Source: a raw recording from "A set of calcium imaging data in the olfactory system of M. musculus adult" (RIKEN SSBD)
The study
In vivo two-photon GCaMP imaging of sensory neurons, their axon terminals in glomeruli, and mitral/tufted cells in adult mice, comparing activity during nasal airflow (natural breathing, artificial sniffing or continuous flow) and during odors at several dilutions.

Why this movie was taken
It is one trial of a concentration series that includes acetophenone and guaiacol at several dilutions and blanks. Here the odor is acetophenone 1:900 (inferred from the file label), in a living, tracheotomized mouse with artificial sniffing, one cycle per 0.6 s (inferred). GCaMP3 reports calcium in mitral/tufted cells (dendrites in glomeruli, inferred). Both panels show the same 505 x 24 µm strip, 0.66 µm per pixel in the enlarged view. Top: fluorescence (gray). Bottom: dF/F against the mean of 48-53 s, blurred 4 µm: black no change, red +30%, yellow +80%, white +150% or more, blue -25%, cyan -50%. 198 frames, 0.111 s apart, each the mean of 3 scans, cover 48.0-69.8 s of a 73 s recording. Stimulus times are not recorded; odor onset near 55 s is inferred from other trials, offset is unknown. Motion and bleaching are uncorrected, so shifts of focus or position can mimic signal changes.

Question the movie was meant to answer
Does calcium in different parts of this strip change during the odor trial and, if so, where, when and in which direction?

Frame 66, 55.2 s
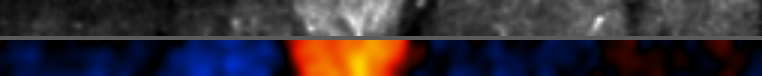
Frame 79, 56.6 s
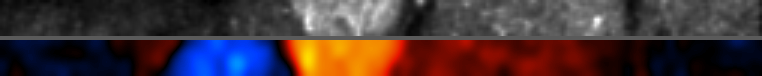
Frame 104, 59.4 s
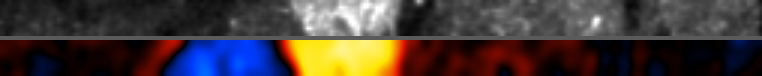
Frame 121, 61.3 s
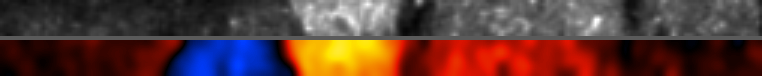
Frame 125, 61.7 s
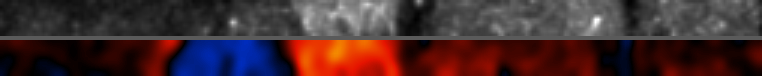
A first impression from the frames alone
The suppressed neighbour loses its airflow rhythm as well as its mean calcium, then regains both within one sniff. Seen: calcium falls 20-25% below baseline from the first odor sniff, the 5-10% sniff rhythm almost vanishes for about six seconds, and a high returns at 61.9 s where the pre-odor rhythm carried forward predicts it. Sniffing evidently continues, because the excited glomerulus pulses throughout. Inference: acetophenone cancels the airflow drive to this glomerulus. It could do so by silencing mechanosensitive or tonically active sensory neurons (for example antagonism or inverse agonism at the receptor), by presynaptic inhibition of their axons, or by shunting the tufts. Prompt recovery at normal phase suggests little lasting adaptation, in contrast to the excited glomerulus. A floor in the calcium signal could also hide a remaining rhythm.

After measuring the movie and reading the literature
Acetophenone silences one glomerulus, airflow rhythm included
In all three acetophenone trials examined in one mouse, one small relay of the smell circuit dropped to low calcium and almost stopped following the artificial sniffs, then picked the rhythm up again within about two sniffs of the odor's end.

Each glomerulus collects input from one type of olfactory sensory neuron. In this mouse two adjacent glomeruli pulse with each 0.6 s artificial sniff even without odor. Acetophenone excites one (G2) and suppresses the other (G1).

What could not be tested comes first. These movies show only postsynaptic calcium, from one strip in one mouse, with no drugs, presynaptic signal or change of airflow. The cause of the suppression, and whether the rhythm is mechanosensory, are untested.

The observation holds in 3 of 3 acetophenone trials. G1's rhythm falls from 7.1 to 1.4 display units at 1:900, 8.0 to 0.9 at 1:300 and 6.8 to 1.0 at 1:2700, then returns. All 12 acetophenone windows lie below every pre-odor window of their trial. G2 keeps pulsing, so sniffing continues. The one blank keeps its rhythm at 15% of the mean, and the one guaiacol trial raises both mean and rhythm. Averaging, smoothing, motion and clipping do not explain a loss confined to one glomerulus and one odor.

G1 misses its upswing within one 0.11 s frame of G2's first response, though a slight earlier deviation at 1:300 makes the order there uncertain, and decays with a time constant of 0.37-0.47 s. The first new peak at 1:900 falls where the pre-odor rhythm predicts it. Full recovery takes about one sniff in two trials and two in the third.

Several results narrow the first reading. The rhythm is reduced, not abolished: a small remainder keeps G1's own phase. Mean and rhythm do not fail separately: a line fitted without the acetophenone windows predicts 1.8 (1.2-2.5) and 1.1 is seen. A detector offset cannot account for the loss, because the dimmest G1 pixels fall to about 13 units and relative amplitude still drops two- to threefold with that offset removed; resting indicator fluorescence or nonlinearity still could hide some rhythm. G2 also shows low mean and weak rhythm after the odor.

Lost sensory drive is slightly favoured because glutamate imaging links suppressed mitral/tufted calcium to suppressed glutamate (PMC8059884), and at 1:300 G1 recovers while G2 is still 52% above baseline; the other two trials do not separate them. Fast inhibition from G2 or unseen glomeruli remains nearly as likely.

Odor suppression of mitral/tufted activity and airflow-locked baseline activity are known. What I did not find is one glomerulus's rhythm followed through suppression with its phase kept. The likely source paper could not be read and may plot this. I score it as a robust new case of a known kind.

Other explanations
(1) Inhibition from the excited neighbour or others (lateral, presynaptic GABA-B, shunting), about 40%. For: G1 fails within one 0.11 s frame of G2's rise in 3 of 3 trials, and before odor G2 leads G1 by about 27 deg (45 ms), enough for a synapse. Against: at 1:300 G1 is back to -11% with normal rhythm while G2 is +52%, though at 1:900 and 1:2700 G2 has fallen nearly to baseline by the time G1 recovers, and GCaMP3 decay and unseen glomeruli weaken the point. During guaiacol, G3 and G4 are strongly excited and G1 is not suppressed, but G2 is barely excited then, so G2-specific inhibition survives.
(2) Floor. Detector offset or clipping as sole cause: excluded. Nonlinear GCaMP3 at low calcium, or resting-indicator fluorescence near 20-22 units, is not excluded: with a floor of 22 relative amplitude is unchanged at 1:900 and 1:2700 (0.25-0.28) and lower only at 1:300 (0.18).
(3) Sniffing stopped: excluded, G2 and G3 keep pulsing.
(4) Processing. Averaging 3 scans leaves about 5.4 samples per sniff and would affect all glomeruli alike; the rhythm survives in G2, in G1 before and after, and in the blank. Smoothing likewise. The 48.0-69.8 s excerpt covers both transitions. The strip is 24 µm high and one plane, so other parts of G1 are unseen. Shift at most 0.37 µm; bleaching cannot reverse. As a cause, about 2%.
(5) Valve or flow change: at most the 11% blank dip.

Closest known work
Nearest: PMC8059884 (passages read). Glutamate and calcium imaged in mitral/tufted tufts; suppressive calcium responses are nearly always accompanied by suppressed glutamate; it offers receptor-level inhibition, adaptation, or reduced external-tufted drive. Same: odor suppresses ongoing tuft signal of a glomerulus. Left as new: following the no-odor sniff rhythm of one glomerulus through suppression, in 3 trials, with its phase-preserved return; not found in the passages read, which are not the whole paper.
PMC6597857 (passages read): states that about a third of mitral/tufted cells show odor suppression of ongoing activity, commoner at 2 Hz artificial inhalation (citing Economo 2016), with detection dependent on baseline. Differs: 0.25 Hz inhalation.
PMC11908152 (passages read): suppressed mitral/tufted glomeruli beside excited ones over concentrations. Differs: awake; no sniff-rhythm analysis seen.
PMC7335155 (passages read): antagonism in sensory neurons for mixtures, not suppression of airflow drive.
PMC7378796 (passages read) and PMC13116878 (passages read): airflow-locked baseline activity; the second cites Iwata 2017 for airflow responses in about 50% of glomeruli (sensory axons) and 80% (mitral dendrites).
Inagaki 2020 and Economo 2016 seen only as citations.

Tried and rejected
Bleed-through from G2 as source of the residual rhythm: rejected by phase at 1:900 and 1:300-1:2700. Motion, clipping, detector offset and sniff arrest: rejected as sole cause.
AGAINST THE FIRST READING: (a) rhythm loss as an event separate from mean loss is not supported; both lie near one line. (b) 'Within one sniff' holds in 2 of 3 trials; 1:2700 takes about two. (c) Rhythm is not fully abolished: a residual exceeds the off-frequency maximum in 3 of 3 trials, though at 1:2700 it is absent at first and reappears later (windows 0.17, 0.79, 1.88, 1.70). (d) Recovered mean differs by trial: about +17%, -7 to -11% and +0 to 7% of baseline at 1:900, 1:300 and 1:2700, so 'regains' is approximate for the mean. (e) G2 falls below baseline after odor in 3 of 3 acetophenone trials, with rhythm 2-4 against 7.6-7.8, and G1 does so partly after guaiacol, so low mean with weak rhythm is not special to G1 or to odor-time suppression. (f) No clear concentration dependence: drop about 41-52%. (g) At 1:300, G1 deviates slightly (|z| about 3) from its extrapolated rhythm from 54.75 s, before G2 rises at 54.97 s; small, and probably drift, so the order of onset there is uncertain. (h) The blank has higher display brightness than the odor trials (G1 90 against 47-54), so it is compared only by relative amplitude.

